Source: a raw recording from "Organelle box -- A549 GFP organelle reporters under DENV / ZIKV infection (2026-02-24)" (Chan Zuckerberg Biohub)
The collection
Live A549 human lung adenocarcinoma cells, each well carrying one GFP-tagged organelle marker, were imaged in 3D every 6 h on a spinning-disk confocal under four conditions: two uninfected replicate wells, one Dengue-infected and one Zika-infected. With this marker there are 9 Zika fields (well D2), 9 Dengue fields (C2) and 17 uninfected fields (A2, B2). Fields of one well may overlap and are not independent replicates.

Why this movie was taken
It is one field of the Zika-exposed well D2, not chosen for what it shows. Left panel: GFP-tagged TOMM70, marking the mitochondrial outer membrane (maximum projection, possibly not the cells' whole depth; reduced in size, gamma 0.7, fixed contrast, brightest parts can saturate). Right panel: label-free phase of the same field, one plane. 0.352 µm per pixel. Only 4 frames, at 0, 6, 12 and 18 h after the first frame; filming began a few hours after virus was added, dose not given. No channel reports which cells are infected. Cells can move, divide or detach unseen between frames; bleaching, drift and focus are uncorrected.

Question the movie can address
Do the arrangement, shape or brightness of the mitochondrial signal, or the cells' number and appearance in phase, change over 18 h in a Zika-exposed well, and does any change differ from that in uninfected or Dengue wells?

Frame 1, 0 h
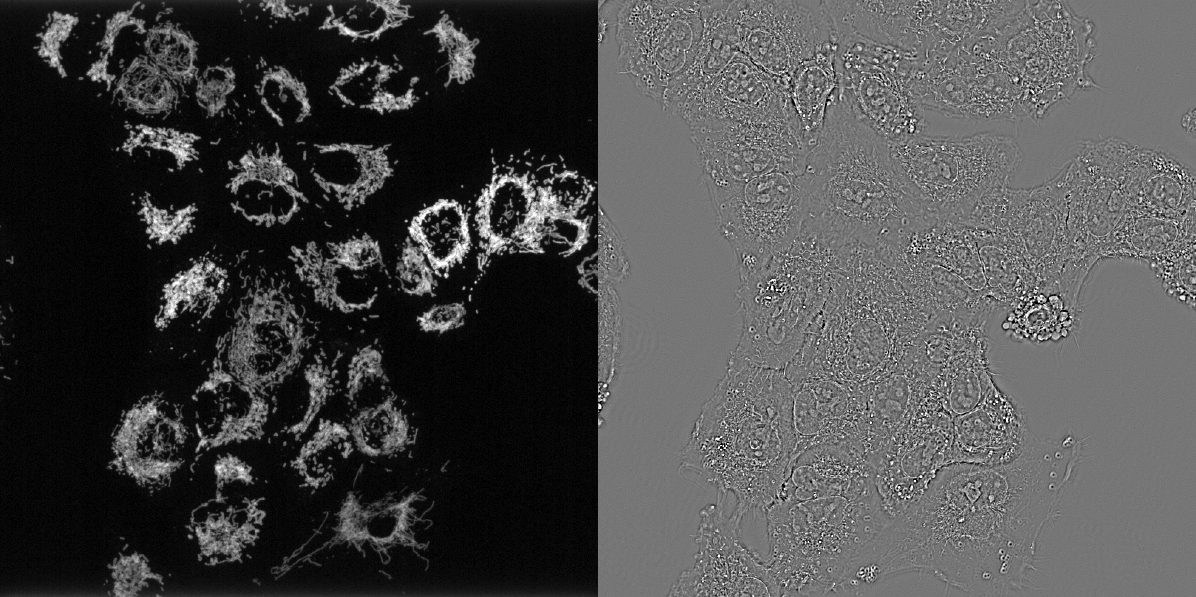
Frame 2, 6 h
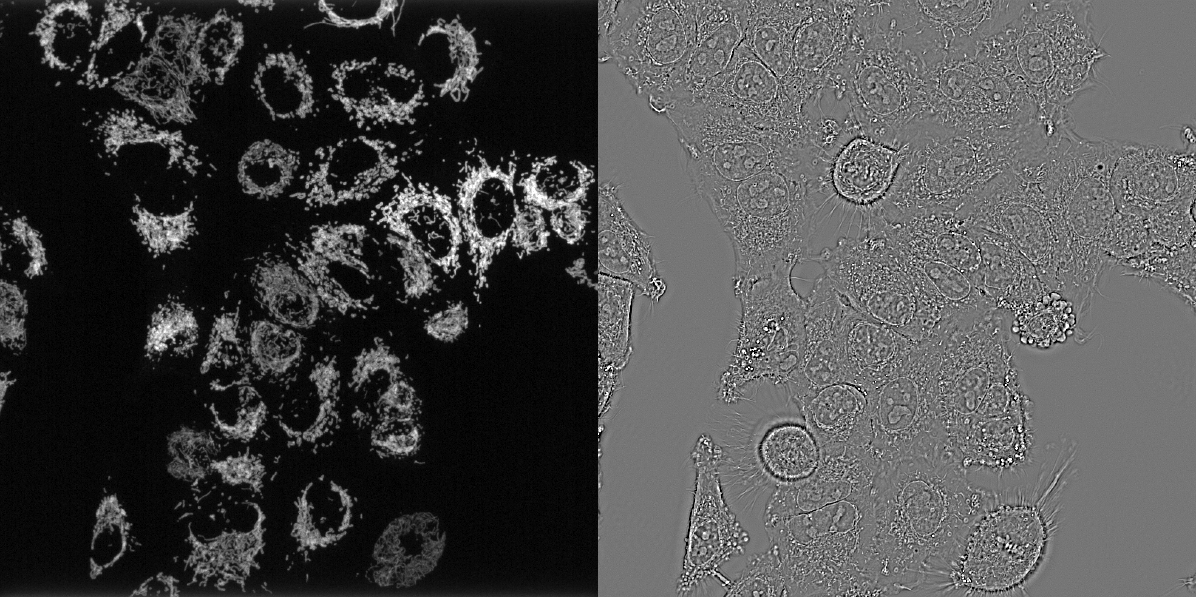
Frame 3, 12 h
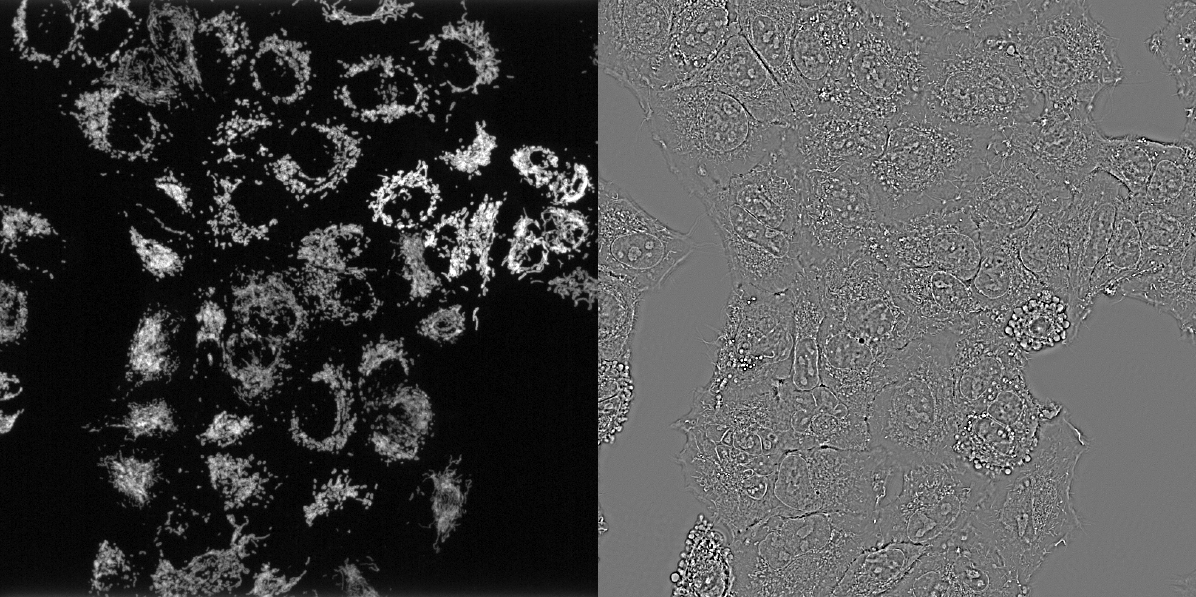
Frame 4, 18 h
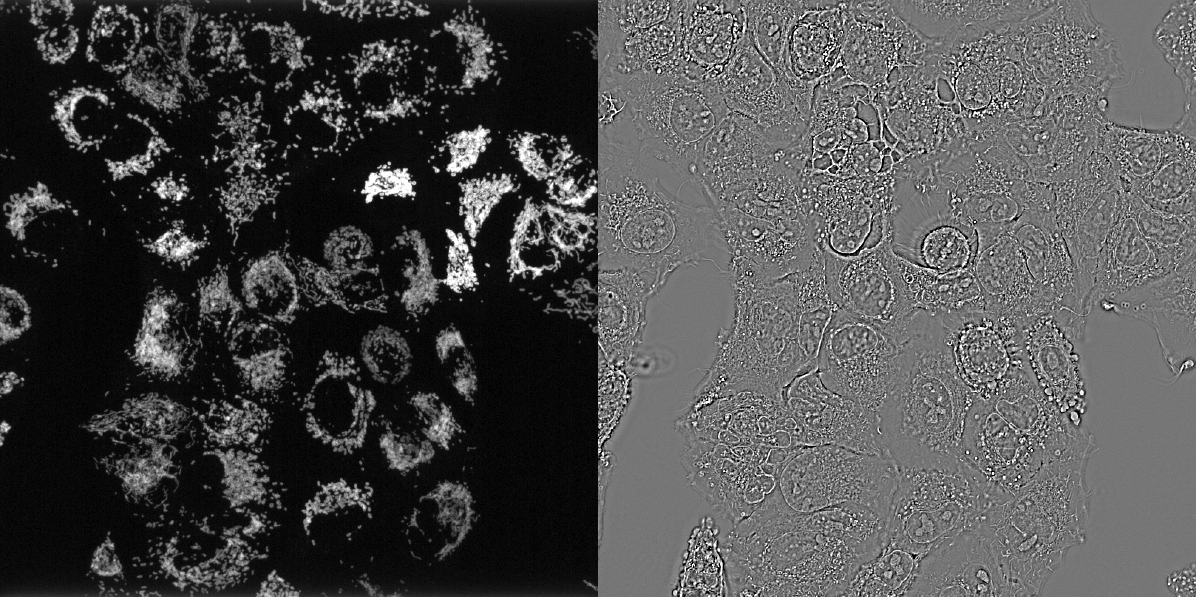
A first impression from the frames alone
Large angular clear compartments with thin shared walls appear within 6 h among crowded nucleus-like bodies. At 18 h, phase shows a group of clear compartments where flat cells lay at 12 h. They press against rounded bodies with nucleolus-like spots. Short mitochondria remain scattered locally, so the cells have not lost them. ER-derived vacuoles are known from Zika infection in other work, but swollen endosomes, macropinosomes, engulfed cells or fluid spaces between retracting neighbours could look the same. No space this large was noted in the uninfected fields viewed, but this is one cluster in one field and may be a rare event.

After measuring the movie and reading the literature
Clear chambers appear beside small nucleus-like bodies
In one spot of one Zika-exposed culture, about ten clear, sharp-walled chambers appeared between 12 and 18 hours among small nucleus-like bodies; whether they lie inside cells or between them, and whether the virus matters, could not be tested.

The tests that would explain this could not be run: no through-focus phase, membrane, dextran, DNA or infection marker is available. What follows is one cluster in one frame of one field.

The observation holds. At 18 h, in the upper middle of the field, phase shows about ten clear, angular compartments with bright thin walls where flat cells lay at 12 h. Hand outlines give about 66 µm2 for the largest and 3-29 for the others. Nine of ten are nearly free of mitochondrial signal; one is 82% covered. Three nucleus-like bodies among them are about 8-10 µm across, smaller than large nuclei nearby. Short mitochondria persist. The compartments are in the phase plane, so fluorescence projection did not make them; but one plane can make a fold or gap look enclosed, and harsher edges at 18 h may exaggerate walls.

I lean to gaps between retracting cells (about 50%, inferred). Similar single spaces appear between cells in the same frame and at a four-cell junction in ZIKV_1 at 0 h, and bare ground with retraction fibres lies beside the cluster. Against it, small chambers look enclosed among organelles, their texture is rougher than open medium, and mean grey cannot tell medium from cytoplasm in this filtered image. Vacuoles remain the main rival (about 25%).

The small bodies may follow an abnormal division (about 25%). Rounded cells lay near this site and near a lower-left site at 6 h, but both overlaps are partial, the upper site lacks such bodies at 12 h, and cells were not tracked.

The honeycomb was seen in 0 of 5 other movies: two Zika, one Dengue, two uninfected. That is an unblinded look at 6 of 35 fields. Both detectors largely missed the known cluster, so they provide no count. Single clear spaces were found in 2 of 5 others, neither uninfected, so I have no uninfected example of the gap I propose. None of this shows a link to Zika.

The record has no paper. Zika-associated vacuoles are reported in myoblasts (PMC7508361) and neural progenitors (PMC9555206), and Zika-infected A549 cells round from about 24 h at MOI 1 (PMC9431523). Either leading reading would be a case of a known kind; what is left is this single unexplained cluster. The archive's phase volume, and blinded counting in all 35 fields, would settle most of it.

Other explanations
1) Intracellular vacuoles (ER, endosomes or macropinosomes), about 25%. For: enclosed small chambers amid organelles; Zika-associated vacuoles are published. Against: angular shape; similar isolated spaces between cells; not seen in the two other Zika fields opened. 2) Cell-in-cell or engulfed neighbour, about 10%. For: crescent space beside the lower nucleus-like body and a small sphere within another body's outline. Against: more chambers than bodies; no closed outer cell shown. 3) Dying cell breaking into blebs or small nuclei, about 10%. For: 8-10 µm bodies. Against: short rod mitochondria persist. 4) Reconstruction or focus artefact alone, about 5%. For: harsher edges at 18 h. Against: the polygons are local. A Zika cause is untested for every reading.

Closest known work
Nearest opened for vacuoles: PMC7508361 (passages), Zika-infected human myoblasts, strong vacuolization and nuclear alterations by EM at 48 h; same idea of chambers plus altered nuclei, but other cells and intracellular location shown. PMC9555206 (passages): membrane-delimited vacuoles at 9 and 16 h, more at 72 h; 217 of 247 infected neural progenitors vacuole-positive. Its timing does not exclude vacuoles here. Nearest opened in A549: PMC9431523 (passages), Zika at MOI 1, more rounding from about 24 h, detached by about 60 h; consistent with retraction, no honeycomb in passages read. PMC4018392 (passages): tick-borne encephalitis virus vacuolates Caco-2 cells with ER caverns. PMC5850360 (passages): cytopathicity, no vacuole passage found. PMC5470047 (Monel 2017, vacuolization and paraptosis-like death, known here only through citations): not readable. PMC5180086 (not opened): mitosis abnormalities in Zika-infected neural progenitors. Left as new: only this one unexplained honeycomb.

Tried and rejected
Smooth-region detector: threshold 10 gave 3 hits in the main 18 h frame (one inside the cluster, one the isolated space) and 0-1 in the others; it also gave 1 in main, 1 in ZIKV_1 and 2 in DENV_3 at 6 h. Threshold 12 gave 13 in main and 0-7 in others at 18 h, hits unchecked. It misses most chambers. Wall-closing detector passed none, even the known cluster. Neither supports absence elsewhere. Watershed areas leaked. Point samples (5x5 px) are too small. The 'crescent' patch in a check read GFP 55, so that space was not shown to be GFP-free. My earlier draft put abnormal division at about 50% and called both sites a fit; rechecking positions in a check lowers it to about 25%.

